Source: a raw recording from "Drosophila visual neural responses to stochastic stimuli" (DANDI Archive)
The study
The authors image neurons of the motion-detection circuit in the optic lobe of living fruit flies during visual stimulation. They alter ion channel expression in single cell types to ask how the timing of inputs to the direction-selective T4 and T5 cells relates to speed tuning.

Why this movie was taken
It is one of many recordings collected to measure the visual responses of individual cell types; this female is a control with no manipulation listed (Mi1_GC6f), and other files show flies with RNAi in Mi1. Mi1 neurons, excitatory medulla inputs to T4, carry GCaMP6f (brighter when calcium rises), imaged by two-photon microscopy at 930 nm. Single greyscale fluorescence panel. The clip is an excerpt, 0 to 59.69 s, 195 frames, each the average of 4 raw frames (about 0.31 s per frame at the stated 13 Hz; the series header says 3 Hz, taken to be an error), so faster changes are blurred. Smoothed by 1 px, fixed contrast, enlarged 2x. Stored frames appear already motion-corrected, so black margins and jumps can occur; bleaching is not corrected. Horizontal stripes or uniform flicker are probably stray stimulus light. The stimulus during this clip, the scale and the orientation are not recorded, and no structures are labelled. The clip was not chosen for its content and may be uneventful.

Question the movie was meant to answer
Does calcium-dependent fluorescence in Mi1 neurons change over time during the visual stimulus session, and if so where and how fast?

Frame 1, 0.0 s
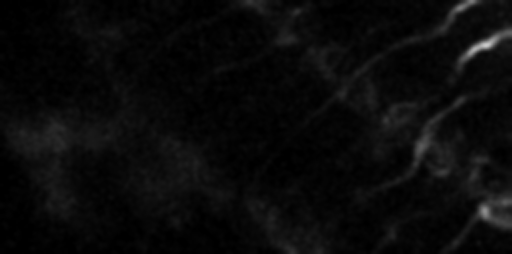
Mi1 is a columnar neuron of the fly medulla, repeated roughly once per visual column. From other work, its cell body lies in the medulla cortex, and its neurite descends through the neuropil with arbors mainly in layers M1, M5 and M9/10. L1, a lamina neuron that hyperpolarizes to light, releases glutamate that inhibits Mi1. When brightness rises, lifting of that inhibition lets Mi1 depolarize, although other routes contribute, because Mi1 resists loss of its glutamate-gated chloride channel in that cell type alone (PMC6845231). Calcium then enters, and Mi1 terminals excite T4 dendrites with acetylcholine. T4 compares such inputs across columns with different delays, so the timing of Mi1's response bears on speed tuning. This control fly supplies the normal timing that Mi1 RNAi flies can be compared with.

At the start, GCaMP6f fluorescence is low in most of the tissue, which fits modest resting calcium, although a plane missing most arbors would also look dim. The dim-centred loops lie in one row crossed by thin processes, so they are more likely layered Mi1 arbors than somata, which would sit in the cortex. The long, curved strands are probably their neurites. The diffuse patches farther away are probably neuropil containing arbors too fine to resolve. One frame cannot separate high calcium from high indicator content, so activity must be judged from change over time.

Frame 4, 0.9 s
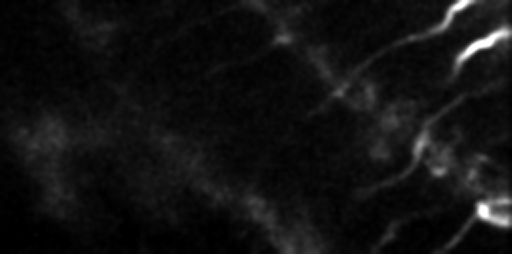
Calcium probably rises in many Mi1 columns together. Between 0.6 and 0.9 s, within one averaged frame, the short outer neurite about doubles in fluorescence, and the long neurite, the middle neurite, the cup-shaped arbor beside it and the near deeper band brighten with it. The lowest ring, which had already begun to gain by 0.6 s, reaches about two and a half times its starting level. That speed is possible for GCaMP6f, and lifted L1 inhibition could depolarize many columns at once.

The neurites stay in place and keep their outlines, which favours calcium over a shift of the brain through the focal plane. The far portion of the long neurite looks fainter for a moment, so a slight focal change may still contribute. The gain is uneven: the lower columns rise most and the farthest neuropil patch least, as expected if they receive different visual input.

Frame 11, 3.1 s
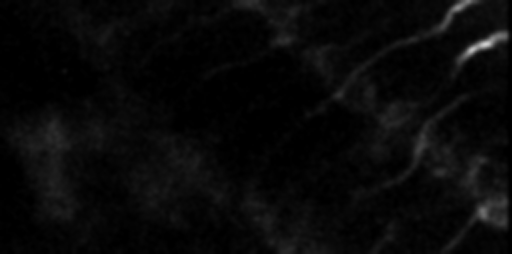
Calcium probably falls in the lower Mi1 columns over about two seconds, at different times in different cells. The lowest ring and middle neurite dim by 1.5 s, recover partly at 1.8 s and then stay low. The short outer neurite keeps most of its fluorescence, with brief dips, until 2.8 s, then roughly halves by 3.1 s. Calcium extrusion and GCaMP6f unbinding could produce the declines, and the rebound could be a second, brief response.

The neurites hold their positions, so a change of calcium explains this better than movement, although the rim of the lowest ring softens and a small focal change cannot be excluded. As the near deeper band dims, a separate diffuse patch beside it stays visible, so the band only seems to spread. The farthest neuropil patch dims less than most other structures, which argues against a uniform loss of signal.

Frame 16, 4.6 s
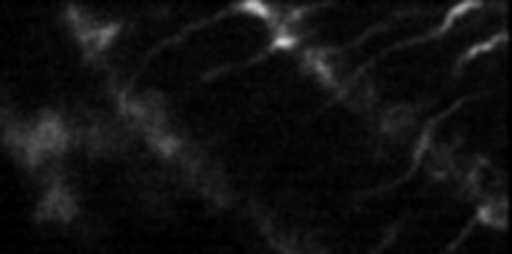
Calcium probably switches abruptly from the lower Mi1 columns to the upper ones. The lower columns brighten first: their ringed arbors, neurites and nearby part of the deeper band peak at 3.4 to 3.7 s. At 4.0 s the uppermost node gains more than twofold within one averaged frame and reaches about four times its earlier level by 4.6 s. The other upper nodes, their side neurites and stretch of the deeper band follow, as does the farthest patch with its rounded lower part. The short outer neurite falls by more than half over the same half second. Neighbouring columns view neighbouring points in space, so light leaving one group and reaching the other could lift and restore L1 inhibition in this way, although the stimulus is not recorded.

Outlines stay in place while the two groups change in opposite directions, which favours calcium over movement. The strand I took for the short outer neurite rises and falls with adjacent neurites, so it is an Mi1 process rather than autofluorescent tissue.

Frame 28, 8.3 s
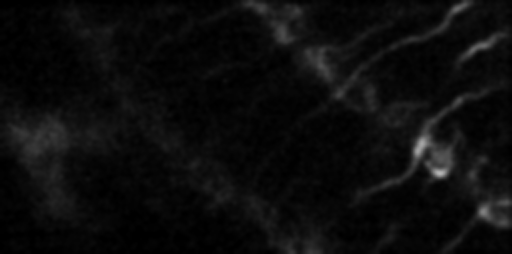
Calcium probably falls in the upper Mi1 columns and rises in successive columns farther down the row. The uppermost node stays bright until about 5.2 s and then fades over roughly two seconds with its deeper arbors, while the ringed node below it stays bright until about 6.8 s. A ringed arbor midway along the row and the lowest visible clump of the deeper band brighten together from about 6 s, peak at 6.8 s and dim together. They may be layers of one column, although no neurite can be traced between them. Next, the cup-shaped arbor and the adjacent middle neurite rise steeply from 7.7 to 8.3 s.

The order runs down the row over about four seconds, as expected if a bright region crosses visual space and lifts L1 inhibition column by column, although a patchy stimulus could also do it. Outlines hold, so calcium explains this better than movement. A diffuse patch beside the deeper band follows another course, fading slowly from about 4 s to less than half by 8.3 s, so it probably belongs to different processes.

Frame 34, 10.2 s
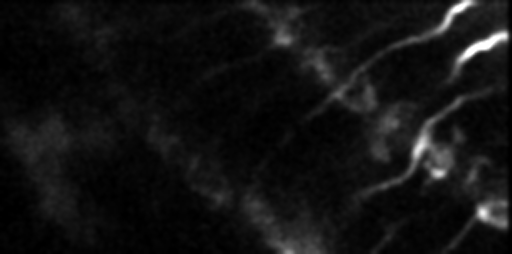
Calcium probably keeps rising in the column of the cup-shaped arbor and middle neurite, then rises in the columns beside it. The middle neurite and cup climb to a peak near 9.5 s, when both are roughly half again as bright as at 8.3 s. The short outer neurite wavers until 8.9 s, jumps by 9.2 s, and from 9.5 s stays so bright that its true peak is clipped. The faint arbor just beyond its inner end becomes visible over the same second, so the two probably belong to one cell, although the gap between them is unlabelled or out of plane. The lowest stretch of the deeper band rises with it. The long neurite and lowest ring gain most at 10.2 s, as the upper nodes recover from a dip around 9.2 s.

The farthest patch fades slightly, so the gain is mainly in the lower columns, as expected if L1 inhibition lifts there. The neurites keep their positions, which supports calcium over movement.

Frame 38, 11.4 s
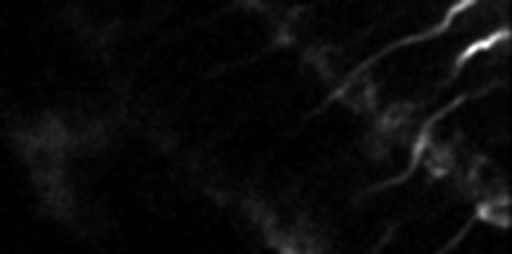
Calcium probably falls in most visible Mi1 columns together, a more shared change than the preceding column-by-column rises. The cup-shaped arbor and middle neurite lose about half of their fluorescence between 10.2 and 10.8 s, then fade more slowly. The short outer neurite drops out of clipping by 10.8 s and then holds at a fairly bright level to 11.4 s. The upper nodes and deeper band also dim, while the farthest patch loses less. If brightness fell across these columns, L1 would release more glutamate and repolarize Mi1, letting calcium entry slow while pumps and buffers clear the ion. The decline is plausible for GCaMP6f, whose unbinding adds to its duration.

The outlines largely hold, which supports a calcium decay, though a small focal shift could still dim everything slightly. The lowest ring drops by 10.5 to 10.8 s and partly recovers by 11.1 to 11.4 s, and the short neurite's slow phase starts at the same time, so these columns may already be driven again.

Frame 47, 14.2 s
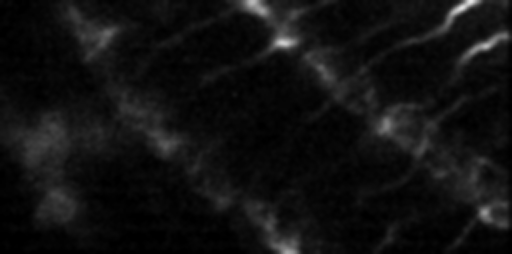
Calcium probably rises and falls once more in the lower Mi1 columns, then switches to the upper ones. The short outer neurite, middle neurite and adjoining ringed arbor dim to a minimum near 12.0 s, brighten to a peak near 12.9 s and drop quickly to 13.5 s. Their outlines hold, as expected if lifted and then restored L1 inhibition drives the columns in step.

At 14.2 s the uppermost nodes brighten about threefold within one averaged frame, together with the deeper arbors along almost their whole band, the ringed arbor beside the middle neurite and the farthest neuropil with its rounded lower part. The short neurite is low at that moment, and the middle neurite stays dim but in place. The neurites keep their positions, so renewed calcium entry in the upper columns explains this better than a new focal plane. The same group switched on at 4.0 s, about 10 s earlier, and again this came as the lower columns went quiet. A repeating visual stimulus that lifts L1 inhibition from one group and then the other would do this.

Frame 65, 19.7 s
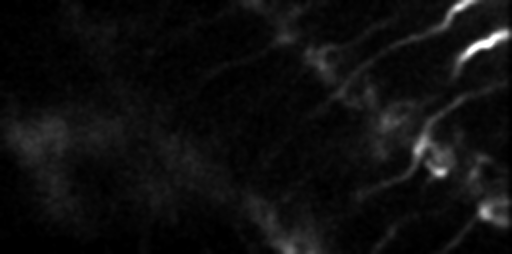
Calcium probably falls in the upper Mi1 columns one after another, then rises in the lower ones. The uppermost node and the deeper arbors fade by about 16.9 s, which fits restored L1 inhibition, but the ringed node farther down the row stays active and brightens again at 17.5 s. The distinct clumps of the deeper band dim, while a diffuse patch beside the band comes on from 14.5 s and then stays steady to 19.7 s. This patch had faded between about 4 and 11 s, so the change from clumps to haze reflects two structures on different time courses rather than another depth.

The short outer neurite jumps at 19.1 s and clips by 19.7 s, when the cup-shaped arbor and the middle neurite's thick segment also about double. The upper nodes fade meanwhile, as expected from column-specific drive. This switch comes about 10 s after the one at 9.2 s, and outlines hold throughout.

By 17.8 s the long neurite runs through the arbor row toward the deeper band, supporting layered arbors along each cell.

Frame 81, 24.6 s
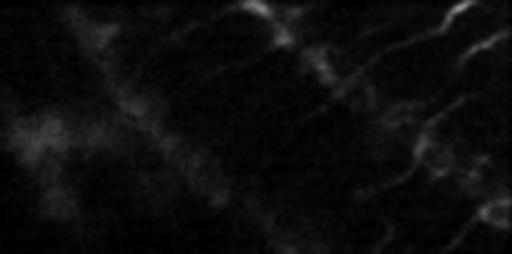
Calcium probably rises and falls repeatedly in Mi1, with columns partly in step and partly independent. Most arbors and neurites brighten by 20.6 s, then dim by 21.2 s, when the short outer neurite falls from clipping within about 0.6 s. That is fast but plausible for GCaMP6f if L1 inhibition returns across many columns. The lowest ring recovers by 21.5 s and the short neurite by 22.2 s, while the middle neurite and cup-shaped arbor stay dim, suggesting drive to only some columns. The long neurite, arbor row and deeper band join in by 23.1 s, then fade by 23.4 to 23.7 s. Outlines hold throughout, good evidence for calcium over movement.

By 24.6 s the upper nodes and upper deep band brighten as the short neurite and lowest ring fade. This switch to the upper columns comes about 10 s after the one at 14.2 s, which itself followed 4.0 s by 10 s, so a repeating visual drive becomes likely. The diffuse patch beside the deeper band begins to fade, as it did after 4 s but not after 14 s.

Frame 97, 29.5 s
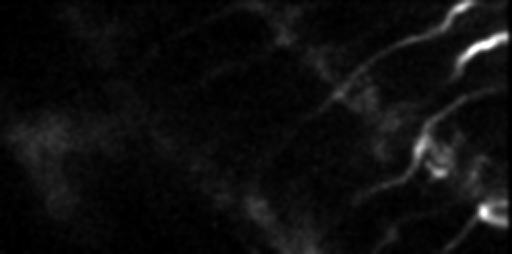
Calcium probably rises in different Mi1 columns at different moments, moving down the row. Most arbors dim by 25.5 s, then the ringed arbor beside the middle neurite and the lowest deep clump brighten strongly from 25.8 to 26.5 s, while the short outer neurite gains only modestly and the middle neurite and cup-shaped arbor stay dim. After a shared dip at 27.1 s, the middle neurite, cup and lowest ring rise steeply and peak near 28.6 s. They dip at 28.9 to 29.2 s, and at 29.5 s they recover in part as the short neurite jumps to clipping and the upper nodes fade. Such changes in dominance within about a second, with outlines largely kept, fit L1 inhibition lifting column by column. The sequence from upper nodes through the ringed arbor to the cup and then the short neurite also ran between 4 and 9.5 s.

The long neurite also brightens at 29.5 s with a deep clump that its faint inner end points toward, so the clump is probably a deeper terminal of that cell.

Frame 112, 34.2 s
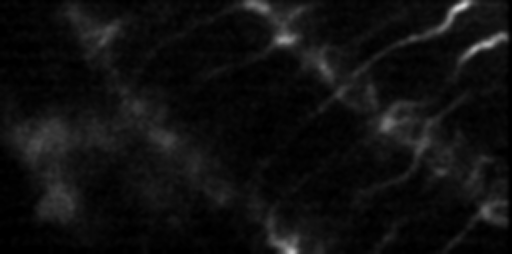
Mi1 calcium probably follows a repeating visual drive. The short outer neurite is clipped or nearly so until about 30.8 s as the middle neurite and cup-shaped arbor fade, then most arbors dip at 31.1 s. The short and long neurites and lowest ring recover from 31.4 s, the lower deep band joins, all are strong at 32.3 to 32.6 s, and they fall sharply by 33.2 s. At 34.2 s the upper nodes, deep band and ringed arbor beside the middle neurite brighten within one averaged frame while the short neurite and lowest ring stay dim.

The upper columns also switched on near 4.0, 14.2 and 24.6 s, and the lower ones near 9.2, 19.1 and 29.5 s, so each group is favoured for about 5 s in a 10 s cycle. A repeated stimulus lifting and restoring L1 inhibition would produce this. The neurites hold their positions, which makes rhythmic movement unlikely, although stimulus timing is unrecorded. The diffuse patch beside the deeper band, dim since about 27 s, returns abruptly at 33.5 s, as at 14.5 s. The ringed arbor now brightens without the short neurite, weakening the proposal that they are one cell.

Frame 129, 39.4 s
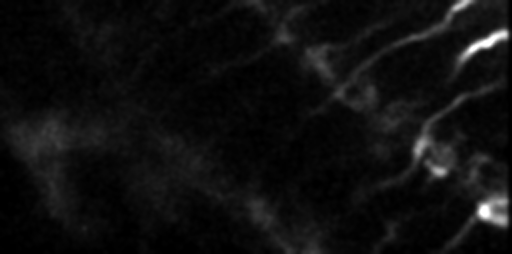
Calcium probably rises in separate Mi1 columns in turn, and the roughly 10 s recurrence continues. After a dip at 35.4 s, the upper nodes recover by 36.0 s, and the ringed arbor beside the middle neurite follows at 36.9 s with the lowest deep clump. Most arbors fade by 37.5 s. The lowest ring then climbs to clipping by 38.5 s while its nearest neighbours change little and its outline holds, which fits lifted L1 inhibition in one column better than movement. By 39.1 to 39.4 s the short and long neurites, middle neurite and cup-shaped arbor join it, as near 10, 20 and 29.5 s, supporting a repeated visual drive.

The ringed arbor and lowest deep clump dim, brighten and dim together, and at 34.2 s a faint process runs between them, so they are probably layers of one Mi1 cell. The upper deep band and farthest patch fade with the upper nodes. The patch's rounded lower part brightens to a peak near 35.7 s and fades by about 37.5 s, as near 5 and 14.5 s, so its changing shape probably reflects activity rather than depth. The diffuse patch beside the deeper band stays steadily bright.

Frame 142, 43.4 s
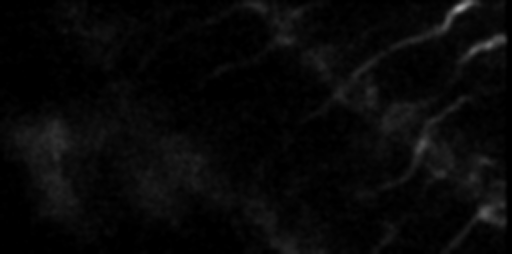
Calcium probably rises in brief pulses in the lower Mi1 columns, then falls across most of them. The lower neurites and arbors dip at 39.7 s, recover at 40.3 s, dip at 40.6 s and peak together at 40.9 s with the lower deep band, before fading. Individual columns keep their own timing. The lowest ring stays very bright, with short dips, until 41.2 s and drops by 42.2 s, while the short outer neurite stays bright until 42.8 s, apart from brief dips, and then falls steeply by 43.4 s. The cup-shaped arbor fades with little recovery after 40.9 s, and the outer part of the long neurite stays comparatively bright until 43.1 s.

The short neurite's late fall comes close to 10 s after those near 13.5, 23.7 and 33.2 s, which strengthens the case for a repeated drive restoring L1 inhibition. However, the lowest ring does not share the late brightness it showed at 32.6 s, so the cycles are not identical. The short neurite also shifts slightly relative to its neighbours at 39.7 s, so focus may exaggerate that dip, but the later pulses occur with outlines in place.

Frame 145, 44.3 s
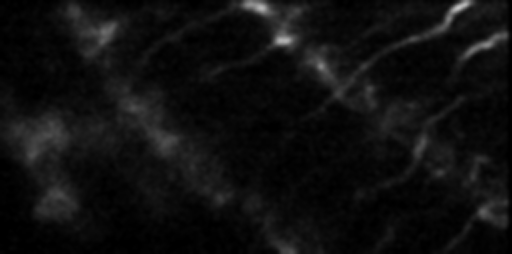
Calcium probably rises again in the upper Mi1 columns, at the phase of the cycle where it rose near 4.0, 14.2, 24.6 and 34.2 s. After most arbors dip slightly at 43.7 s, the upper nodes and deep band brighten abruptly by 44.0 s, and by 44.3 s the uppermost node is about five times its level at 43.7 s. The short outer neurite recovers only slightly, while the middle neurite and lowest ring gain little. A repeated stimulus lifting L1 inhibition mainly from the upper columns would explain this timing and unevenness.

The neurites keep their positions and outlines, so a focal shift is not needed. The deep band's clumps now outshine the diffuse patch beside it, which is still present, so the apparent change from haze to clumps is mostly the upper columns switching on. The farthest patch and its rounded lower part brighten at the same time, as in most earlier upper phases.

The outer row, deep band and farthest patch now brighten together. The row and deep band could be successive layers of the same Mi1 cells, but their identity as M1, M5 or M9/10 cannot be settled from this view.

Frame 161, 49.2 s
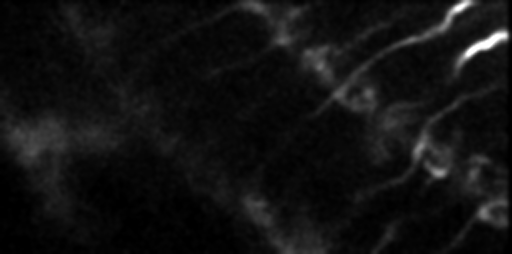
Calcium probably stays high in the upper Mi1 columns for about three seconds, then passes to the lower ones as the cycle returns to the phase seen at 39.4 s. The upper nodes, upper deep band and farthest patch remain bright to about 47.7 s and fade by 48.6 s. Within that period the ringed arbor beside the middle neurite and the lowest deep clump brighten together at 44.9 to 45.5 s, then fade, supporting one cell. The lowest ring rises weakly to 48.0 s and falls back. At 48.9 s most arbors, including the upper nodes, brighten together for a moment. The short outer neurite jumps with them and clips at 49.2 s, with smaller gains in the long and middle neurites, cup and lower deep band. Outlines barely change, so restored and then lifted L1 inhibition explains this better than movement.

The diffuse patch beside the deeper band fades slowly through the whole interval, as it did after 4 and 24 s. At 45.2 to 45.8 s a faint process seems to link the dim short neurite to the ringed arbor, so the two may still be one cell despite their separate responses at 34.2 s.

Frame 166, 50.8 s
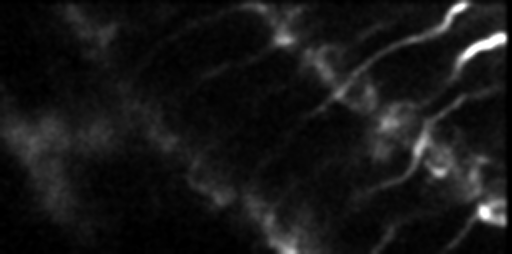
Calcium probably falls briefly in most visible Mi1 columns, then rises sharply in several of them together. The cup-shaped arbor and middle neurite peak slightly at 49.5 s, then dim with the long neurite, arbor row and deep band until 50.2 s. By 50.5 s the lowest ring nearly triples within one averaged frame and starts to clip, and the lowest deep clump more than doubles. The ringed arbor beside the middle neurite climbs with them to its highest level so far by 50.8 s. The cup and middle neurite gain less. Outlines hold, so rapid calcium entry after L1 inhibition lifts fits better than movement. Similar shared dips and recoveries came near 21 to 22, 31 to 33 and 40 to 41 s, supporting a repeated drive. The short outer neurite stays clipped, hiding any dip.

The upper nodes, upper deep band and farthest patch gain mainly by 50.8 s, so this rise spreads beyond the lower columns. The diffuse patch beside the deeper band is now dim, which leaves the band's clumps standing out. A faint process again reaches from the short neurite toward the ringed arbor, strengthening the case that they are one cell.

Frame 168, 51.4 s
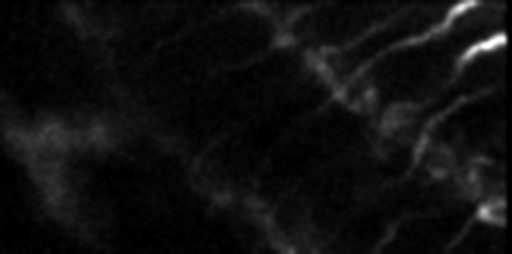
Calcium probably falls in most visible Mi1 columns at once, ending the brief rise that peaked near 50.8 s. The lowest ring drops from clipping within one averaged frame, and the middle neurite, cup-shaped arbor, ringed arbor and lower deep band dim with it, then fade further by 51.4 s. Through 51.1 s their outlines hold, so L1 inhibition returning across many columns while calcium is cleared explains this first drop well; the speed is fast but plausible for GCaMP6f. Similar shared falls near 10.8, 21.2, 31.1 and 40.6 s support the roughly 10 s drive. The short outer neurite stays clipped, so its column may still be driven or its decline may be hidden.

At 51.4 s the middle neurite loses its inner tail while a thin upper neurite becomes clearer, so a slight focal change may add to the loss. The farthest patch barely dims as the lower deep band fades, as expected if it follows the upper columns rather than the lower ones.

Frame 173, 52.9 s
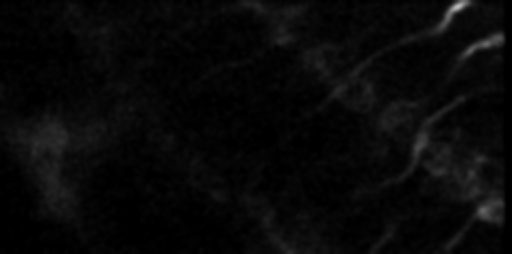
Calcium probably falls next in the column of the short outer neurite and stays low across most visible Mi1 columns. The short neurite halves by 51.7 s, after its neighbours had begun to dim, then declines much more slowly through 52.9 s. Its column was therefore probably driven a little longer, although clipping still hides the exact onset. The upper nodes, ringed arbor and deep band also drop by 51.7 s and fade further by 52.3 s, as expected when L1 inhibition persists while Mi1 clears calcium and GCaMP6f unbinds. The outer part of the long neurite regains a little by 52.6 s, but there is no shared recovery like those near 22.2, 32.6 and 41.2 s, so the lower columns end this active phase early and the roughly 10 s cycles vary.

The neurites keep their positions, so falling calcium explains most of the loss, though small differences in the middle neurite's inner tail leave room for a slight focal change. The farthest patch dims too, and the diffuse patch beside the deeper band is near its lowest level.

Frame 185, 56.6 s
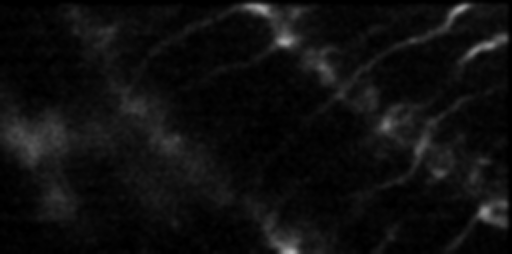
Calcium probably rises again in the upper Mi1 columns, then in a separate column lower along the row. The short and long outer neurites brighten slightly at 53.5 s, but by 54.2 s the uppermost node and upper deep band take over, and those neurites are faint by 54.8 s. This comes about 10 s after the rise near 44.0 s, again fitting repeated lifting of L1 inhibition. The uppermost node and an upper deep clump strengthen near 54.5, 55.4 and 56.6 s and weaken between. A thin neurite from that node curves toward the clump, so they are probably layers of one cell.

By 56.6 s the ringed arbor beside the middle neurite and the lowest deep clump jump together, as in earlier paired responses, while the middle neurite changes little. This favours column-specific calcium entry. The diffuse patch beside the deeper band returns by 54.2 s and then holds steady, as it did near 14.5 and 33.5 s, so it alternates between high and low about every 10 s. Mi1's upper responses are weaker than at 44 to 46 s, so equal phases of the cycle do not give equal responses.

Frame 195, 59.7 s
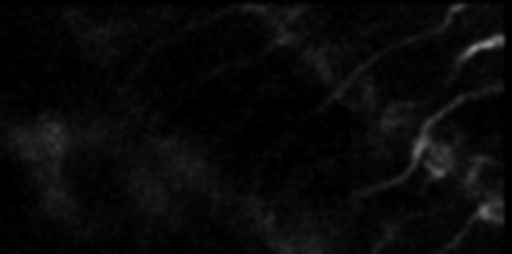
Calcium probably peaks and falls in the column of the ringed arbor and lowest deep clump, then rises weakly in neighbouring columns as the roughly 10 s cycle returns. The pair brightens to 57.2 s and dims by 57.5 s, while the lowest ring strengthens to 57.5 s before fading.

At 58.2 s the focal plane clearly shifts for a moment: the middle neurite blurs, other thin neurites appear, and a process links the short outer neurite to the ringed arbor. This is the best evidence that they are one cell, although their separate responses at other times then require a depth difference or separate compartments.

By 58.8 s the earlier view returns, with the middle neurite and cup-shaped arbor brighter than in the similar view at 57.5 s. They climb to 59.4 s and fall back slightly at 59.7 s. The short neurite gains only a little at 59.1 s and then levels off, far below the clipping it reached by 29.5 and 49.2 s, while the upper nodes and deep band fade. The timing fits lifted L1 inhibition in the next lower phase, but the response is still weak when the clip ends. Without stimulus timing, Mi1's response delay cannot be established.

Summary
Mi1 carries brightness increases to T4. From other work, light hyperpolarizes L1, lifting its glutamatergic inhibition; Mi1 depolarizes, calcium enters, and acetylcholine release excites T4 dendrites. Other inputs also support this response, since Mi1 resists cell-type-specific loss of the glutamate-gated channel (PMC6845231). Here GCaMP6f fluorescence alternated between two groups of Mi1 columns in a cycle of about 10 s. The upper columns and farthest patch switched on near 4.0, 14.2, 24.6, 34.2, 44.0 and 54.2 s, and the lower columns roughly 5 s later (near 9.2, 19.1, 29.5, 39.1 and 49 s). Within the upper phase, activity often moved down the row, from the upper nodes through the ringed arbor to the cup, then the short outer neurite. Faster shared dips, near 10.8, 21.2, 31.1, 40.6 and 51 s, and single-column responses, such as the lowest ring at 38.5 s, came on top. A diffuse patch beside the deeper band followed its own 20 s cycle. These regular switches with stable outlines probably reflect a repeated visual drive that reaches different columns at different times. The focal plane shifted clearly only at 58.2 s.

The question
Yes. Mi1 fluorescence changes over time in the outer neurites, the arbor row and the deeper band, and in the farthest patch. Columns can switch on within one averaged frame (0.3 s), with up to about fivefold gains in two frames, and mostly fade over one to three seconds. Position in the 10 s cycle accounts for about 40 to 70% of the variance in the upper nodes, short outer neurite, cup and lowest ring, but little in the ringed arbor. Calcium is the best explanation for most changes, because neighbouring groups change in opposite directions while the neurites stay in place. Movement clearly confounds only 58.2 s, though slight focal changes elsewhere cannot be excluded. Clipping hides peaks of the short neurite and lowest ring, averaging blurs onsets, and unrecorded stimulus timing leaves the drive and Mi1's response delay unproven.

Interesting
1. Upper and lower Mi1 columns alternate about every 5 s, and a weaker 10 s recurrence appears in another recording of the same fly. This points to a repeated stimulus moving between parts of visual space rather than to a wandering focus. Cycles still differ: the lowest ring is bright at 32.6 s yet dim at 42.2 s. Recurrence: very sure; visual cause: moderately sure. Test by aligning to stimulus records, imaging in darkness and adding a calcium-insensitive red marker.

2. The diffuse patch beside the deeper band is high until 4 s, then from about 14 to 24, 34 to 44 and after 54 s. It comes on within about a second but fades over several. It may belong to another cell or process that follows a feature alternating every 10 s. Time course: very sure; identity: unknown. Test with single-cell labelling.

3. The ringed arbor beside the middle neurite and the lowest deep clump brighten together (6.8, 36.9, 45.2 and 57.2 s), probably as layers of one cell. Moderately sure. The short outer neurite seems linked to that ringed arbor at 58.2 s, yet often stays dim when it brightens. If they are one cell, calcium may be compartmentalized; depth differences could mimic this. Low confidence. Test with fast volumetric imaging of one Mi1 cell, alongside voltage imaging.

